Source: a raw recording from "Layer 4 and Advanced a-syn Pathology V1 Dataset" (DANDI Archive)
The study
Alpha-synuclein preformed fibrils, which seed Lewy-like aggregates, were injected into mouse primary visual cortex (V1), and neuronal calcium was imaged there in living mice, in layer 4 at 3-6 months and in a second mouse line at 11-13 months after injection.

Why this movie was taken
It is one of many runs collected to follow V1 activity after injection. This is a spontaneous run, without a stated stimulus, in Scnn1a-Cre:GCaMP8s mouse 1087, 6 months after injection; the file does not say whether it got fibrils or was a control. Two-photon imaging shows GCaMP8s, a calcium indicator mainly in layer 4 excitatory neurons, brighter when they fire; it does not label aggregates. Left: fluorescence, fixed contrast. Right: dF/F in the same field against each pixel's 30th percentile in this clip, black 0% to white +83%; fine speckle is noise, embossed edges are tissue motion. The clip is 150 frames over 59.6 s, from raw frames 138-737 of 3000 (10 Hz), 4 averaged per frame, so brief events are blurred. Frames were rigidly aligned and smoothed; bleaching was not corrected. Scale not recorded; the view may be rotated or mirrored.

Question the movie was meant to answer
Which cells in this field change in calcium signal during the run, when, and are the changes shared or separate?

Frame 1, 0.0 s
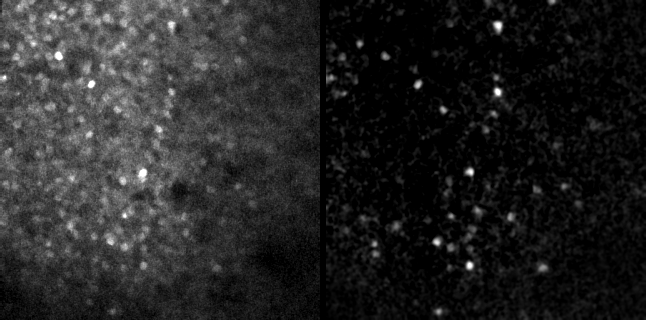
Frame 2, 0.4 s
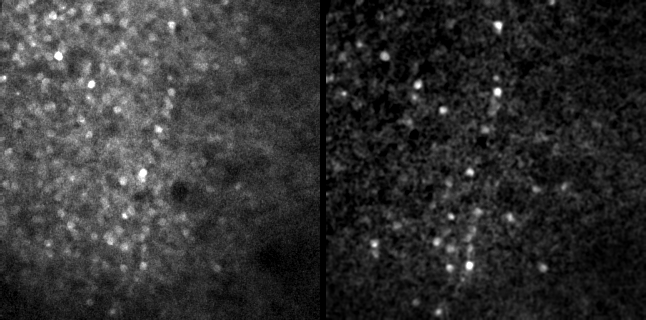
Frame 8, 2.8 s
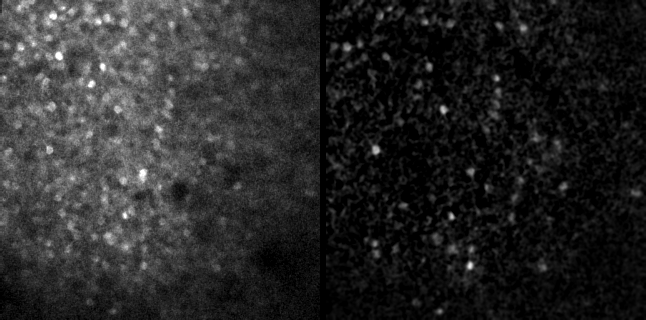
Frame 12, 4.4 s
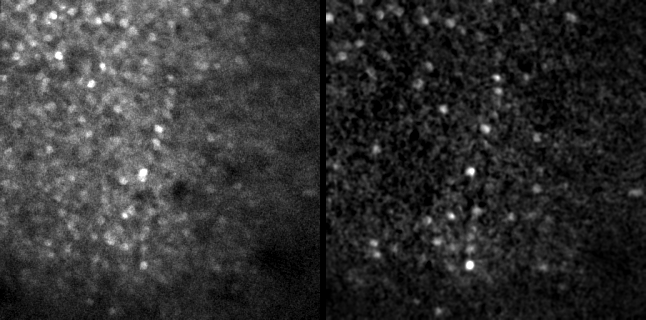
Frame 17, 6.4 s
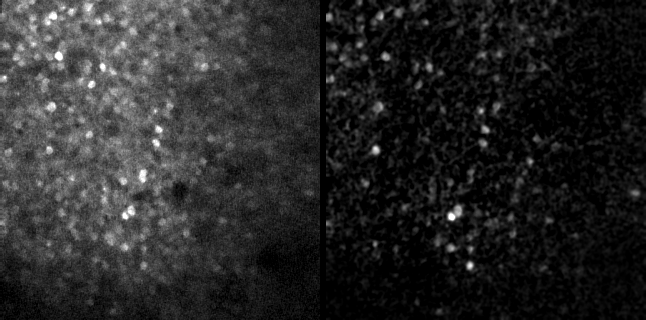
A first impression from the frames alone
A small set of neurons recurs three times, with C gaining on A and B each time. Frames: A and B are strong and C moderate at 0.0 s, then C is strongest at 1.6 s and outlasts A. At 13.6 s A is strong, B moderate and C weak; by 15.2 s C matches or exceeds A. At 49.2 s A and B are strong with C not evident; all three are up at 50.8 s, and C leads at 52.4 s as A and B fade. The set is mostly absent from about 20 to 47 s. The notes report early cells returning but not a repeated order. Inference: this could be a recurring assembly with a slow sequence, because a common focus shift should not reverse which cell is brighter in the same direction three times. Three repeats among many cells could still be chance, and lags of over a second are far longer than synaptic delays.

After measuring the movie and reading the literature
Cells co-activate repeatedly; no fixed order shown
Three mouse visual cortex cells do light up together three times in a minute, but one of them is also often active without the others, and the apparent rule that one cell always peaks last fails in the middle episode.

First, what could not be done. The decisive test, A/B-to-C timing over the full 3000-frame 10 Hz run, was not available. Neither were behaviour, axial position or the same cells in another run. What follows rests on three episodes in one minute, the first cut off at its start.

Three neurons in a layer 4-labelled field of mouse visual cortex were said to recur together three times, with C gaining on A and B each time. The co-activity and the quoted brightness changes are there in 3 of 3 episodes. But A is not tied to the group: 14.8 of its 26.4 active seconds are without B or C.

The grouping itself is more than chance. Twenty-nine cells picked by their similarity to B and C in the first 24 s still follow them in the remaining 36 s (mean r 0.42 against 0.02 for 170 others, p 0.013), including after the population mean is removed. So 'recurring assembly' holds for this clip, but for dozens of cells rather than three.

The sequence does not hold. B-to-C lag is +0.8, -0.8 and +1.6 s. In the middle episode C rises and falls before B; in the last it does both after B. ROI size and neuropil factor do not change the lag signs. A-to-C lag is positive in 3 of 3 episodes, which speaks for an order, although centre of mass disagrees in the truncated first one.

Among 24 of 206 cells active in all three episodes, peak order is not preserved. That test catches a planted 24-cell sequence every time but only 10-22% of sequences of 3 to 8 cells, so it excludes only a population-wide order. Several results lean the other way: the reader's windows give p 0.001 with, and 0.035 to 0.007 without, A, B and C, and one of six rank tests gives p 0.017. These windows were chosen for the pattern; shifting them gives p 0.14, and C leads in all three episodes in 6.3% of random window sets.

Lateral motion is small. A background-texture component does correlate with B and C, so some focus contribution remains possible. Averaging to 0.4 s cannot create lags of a second; the short excerpt can make three repeats look like a rule.

I conclude that a shared, recurring co-active group is present without a demonstrated fixed order. Its cause is untested. Such groups, and sequences, are already reported in healthy mouse visual cortex (PMC8376248); what remains is another instance in a layer 4 line. Injection status is unknown, so nothing here bears on alpha-synuclein.

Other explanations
1. Small real slow sequence with C late: about 15%. For: A-C lag positive 3 of 3, reader-window p values, low power of the order test for few cells. Against: B-C order reverses in 1 of 3 episodes, A is often active without B and C, and 66 of 142 pairs with best r>0.7 have a non-zero best lag.
2. Chance coincidence of unrelated cells: about 5% for the grouping. Against: held-out group test p 0.013; 47 of 199 cells away from B and C correlate above 0.4, against at most 19 in shifted traces. Caution: slow traces with few episodes give few independent events, and B-C was a selected pair. Chance does suffice for the order.
3. Focus or motion: about 5%. Against: residual shift SD 0.14 and 0.24 px, cell-trace correlations with shift at most 0.29 and with sharpness at most 0.26 in size; no clear opposing set (24 cells below -0.3; shifted mean 19, max 44). For: the second background-texture component, 11.7% of variance, correlates 0.67-0.69 with B and C; axial movement is not excluded.
4. Display, averaging, excerpting. Single-slice planes, so no projection. Averaging 4 raw frames gives 0.4 s steps: it hides finer order but cannot itself make lags of 0.8-1.6 s. The dF/F panel clips at 83%, hiding B and C peaks; I used the left panel (0.1% saturated). Excerpting matters: 600 of 3000 raw frames, first onset cut off, three episodes only. ROI and neuropil choices do not alter the lag signs.

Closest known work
Nearest: PMC8376248 (passages read). Same: recurring co-active groups in spontaneous activity of awake mouse visual cortex, tested by circular shifts, and temporal sequences found with seqNMF (windows about 1 s) persisting across days. Differs: layer 2/3, GCaMP6, many sessions. Left as new here: only another instance, in a layer 4 line in a fibril study with unknown injection status.
PMC10781645 (passages read). Same: slow periodic activity in some visual cortex cells, more synchronous and more speed-correlated than entorhinal cortex. Differs: it looked for minute-scale oscillatory sequences, and found none in visual cortex.
PMC8643497 (passages read). Same: fibrils and two-photon calcium; higher spontaneous activity and whisking-linked correlations. Differs: somatosensory layer 2/3, striatal injection; no sequences in the passages read.
PMC3689151 (abstract only): repeating spike sequences in hippocampal CA3 ex vivo, millisecond scale.
PMC6737089 (abstract only): avalanches in layers 4 and 2/3 of auditory cortex.

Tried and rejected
Independent circular shifts of all cells as a test of order: they destroy shared activity, so synchrony alone passes. Literal triplet test at the reader's windows (p 0.001): windows were chosen for the pattern; it fades with shifted or random windows. Motion/focus: not supported, not fully excluded. ROI and neuropil variants: lag signs unchanged. Following the same cells into another run: different field. Could not be run: the lag test on the full 3000 frames at 10 Hz, and any test against behaviour or measured axial movement.

